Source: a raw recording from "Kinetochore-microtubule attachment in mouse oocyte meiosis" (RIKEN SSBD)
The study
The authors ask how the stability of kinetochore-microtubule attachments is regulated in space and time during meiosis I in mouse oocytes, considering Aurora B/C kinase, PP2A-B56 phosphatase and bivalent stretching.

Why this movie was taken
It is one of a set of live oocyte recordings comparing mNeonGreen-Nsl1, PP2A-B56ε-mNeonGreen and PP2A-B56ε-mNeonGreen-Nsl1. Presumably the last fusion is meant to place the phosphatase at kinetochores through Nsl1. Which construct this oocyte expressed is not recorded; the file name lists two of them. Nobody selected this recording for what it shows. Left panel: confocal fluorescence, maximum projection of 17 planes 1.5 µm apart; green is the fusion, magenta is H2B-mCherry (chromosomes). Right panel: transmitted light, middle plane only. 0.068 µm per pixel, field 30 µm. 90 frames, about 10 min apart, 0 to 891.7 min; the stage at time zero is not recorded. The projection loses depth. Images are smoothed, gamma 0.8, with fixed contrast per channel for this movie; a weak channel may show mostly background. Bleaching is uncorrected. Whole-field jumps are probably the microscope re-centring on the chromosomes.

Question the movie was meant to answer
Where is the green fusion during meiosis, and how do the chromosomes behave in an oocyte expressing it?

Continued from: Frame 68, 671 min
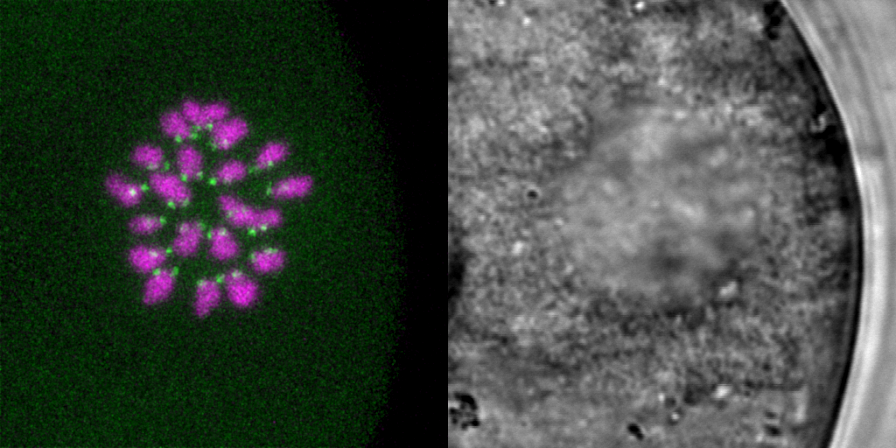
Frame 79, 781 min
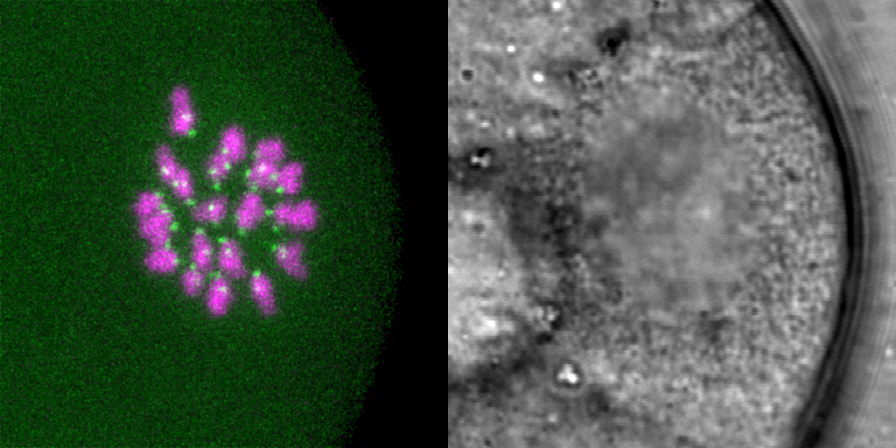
The oocyte held a meiosis II array on its spindle for about 90 min, and that array has now become disordered. From 691 to 761 min the bunch at the upper edge spread out and about 20 chromosomes stayed evenly spaced, the peripheral ones with arms outward and fusion puncta inward. This steadiness fits microtubules holding the sisters in a metaphase-like state, and perhaps the normal metaphase II arrest.

Between 771 and 781 min, one chromosome came to lie apart, still with puncta toward the group, while others bunched along one side. A tilting spindle could expose stagger previously hidden in depth, or some attachments may have loosened. About 20 bodies remain, so anaphase II is not evident.

The large rounded structure on the spindle's inward side is not new: it has lain there, in and out of focus, since about 511 min. It excludes H2B-mCherry, and similar spheres sit inside sibling oocytes even before or soon after nuclear envelope breakdown, so it is probably a long-lived inclusion such as a vacuole or injected droplet rather than a polar body. Kinetochore labelling persists.

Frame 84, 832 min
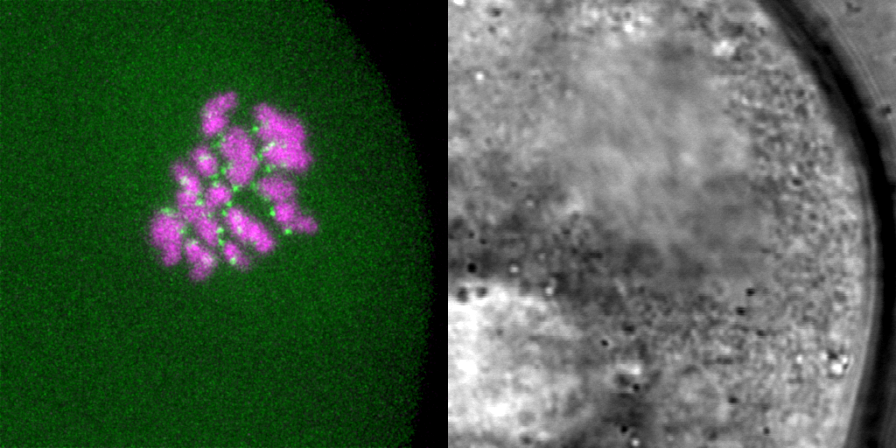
The oocyte is still in a meiosis II array, and its spindle is probably tilting from an end-on toward a more oblique view. At 792 min about 20 chromosomes were again fairly evenly spaced, so the disorder noted at 781 min was partly transient. From 802 min chromosomes bunched on the cortical side, and by 832 min the array had become shorter and denser, roughly 13 by 10 µm against 16 by 12 µm at 792 min, with bodies overlapping. A tilted plate would produce this, since chromosomes at different depths then project onto one another; crowding through real rearrangement remains possible.

Attachment appears to hold. The outlying chromosome drew closer to the group, which accounts for part of the shortening, and its kinetochores still face the group, which weakens the loosening explanation. Peripheral chromosomes still point fusion puncta inward and arms outward.

Overlap now prevents a reliable count, but no second set has emerged, so anaphase II is not evident. The fusion stays at kinetochores, and the rounded structure persists beside the spindle without H2B-mCherry.

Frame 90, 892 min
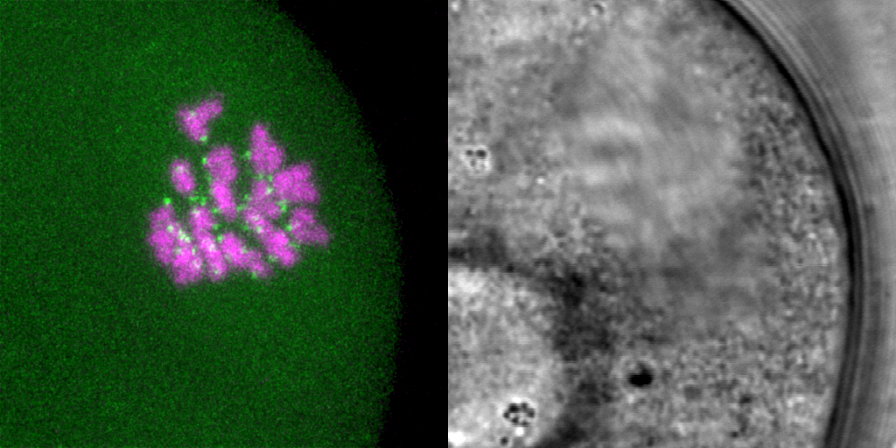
The oocyte ends the recording still holding chromosomes in meiosis II, about 14 h after envelope breakdown, with sisters apparently unseparated. No second chromosome set emerges, which fits the metaphase II arrest in which mouse eggs normally await fertilisation, maintained by APC/C inhibition through Emi2. A true metaphase plate was never shown, though.

The array opened from its dense form into a broader triangle by 862–872 min, so the tilt suggested at 832 min did not progress steadily; reorientation and real rearrangement remain entangled. After 872 min one chromosome at the apex moved away from the group. By 892 min it is forked, with fusion puncta toward the group, as expected for splayed sister arms joined at their centromeres. It could have lost balanced attachment, or simply be exposed by spindle tilt. Elsewhere, peripheral chromosomes mostly keep arms outward and puncta inward.

The fusion remains at kinetochores, as it has through meiosis I and into meiosis II apart from its dimming around anaphase I, but localisation alone leaves the construct unresolved. The rounded structure persists, still unidentified.

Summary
A mouse oocyte enters two meiotic divisions without a full interphase between: microtubules stretch crossover-linked homologues at kinetochores, then hold sisters joined at their centromeres. This oocyte began in prophase I, with chromatin and fusion patches around the nucleolus. Its nuclear envelope broke down between 20 and 40 min, and by 80–120 min individual bivalents carried small fusion puncta. A few were stretched by 120–170 min and most by 250–260 min, implying bipolar tension, although microtubules were unlabelled. The bivalents stayed staggered until about 331 min, then congressed by 351–381 min into a band two or three deep, their spread along the spindle axis falling from about 19 to 11 µm. The spindle or the whole cell then turned toward an end-on view. Homologues probably parted around 451–461 min, about 7 h after breakdown, as kinetochores lost most of their fusion signal. The retained set compacted by 521 min; kinetochores had largely regained the fusion by 531 min, and chromosomes re-individualised by about 561 min without a visible nucleus. About 20 chromosomes then formed a meiosis II array, most ordered at 641–761 min. Sisters remained apparently unseparated at 892 min, consistent with metaphase II arrest, though a true plate was not demonstrated.

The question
The movie answers this partly. Localisation is clear: the fusion marks chromatin patches, probably clustered centromeres, at 0 min, then kinetochores, shown by puncta at bivalent ends (260, 381 min), a transient dimming around anaphase I (461–511 min) and inward-facing puncta in meiosis II (651, 892 min). Chromosome behaviour is also fairly clear: stretching by 260 min, alignment by 351–381 min, probable anaphase I at 451–461 min and a meiosis II array at 651 min. Anaphase was seen near end-on and its partner set was lost, so segregation accuracy and polar body extrusion are unknown. File names in the set list only the two Nsl1 fusions, so kinetochore localisation is probably driven by Nsl1; whether this oocyte's fusion also carries the phosphatase cannot be told from localisation. Of three sibling oocytes, also of unrecorded construct, two entered anaphase I roughly 4.5 and 6 h after breakdown and one stayed in meiosis I to the end, so this oocyte's 7 h cannot be attributed to kinetochore-targeted PP2A-B56.

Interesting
First, stretching preceded alignment. Most bivalents were stretched by 250–260 min but congressed mainly after 331 min, still elongated. Centring may need spindle maturation or arm-pushing forces beyond bipolar tension. I am fairly confident of the order, less of the cause; 3D tracking with labelled microtubules and chromokinesin depletion would test it.

Second, the fusion redistributes. Through meiosis I the diffuse signal falls steadily while kinetochore signal nearly doubles (80 to 380 min). Kinetochores then lose about two thirds of their displayed signal around anaphase I (461–501 min) and regain most of it by 531 min, with H2B-mCherry far steadier; diffuse signal climbs again from about 551 min. A sibling oocyte filmed side-on shows the same kinetochore loss, with fusion gathering between the parting sets. Outer-kinetochore disassembly and reassembly is likely, since Dsn1 also declines at anaphase kinetochores in HeLa cells (PMC8595645). I am fairly confident of the pattern, less of the cause, because zero on the display hides weak signal and bleaching may add to the early diffuse loss; raw 3D intensities, identified constructs and FRAP would test it.

Third, the meiosis II array loosened after 771 min, and one forked chromosome stood apart by 892 min, its puncta facing the group. Attachments or spindle structure may be weakening, or tilt may expose hidden stagger. Confidence is low; labelled microtubules, cold-stable attachment assays and matched controls could distinguish these.

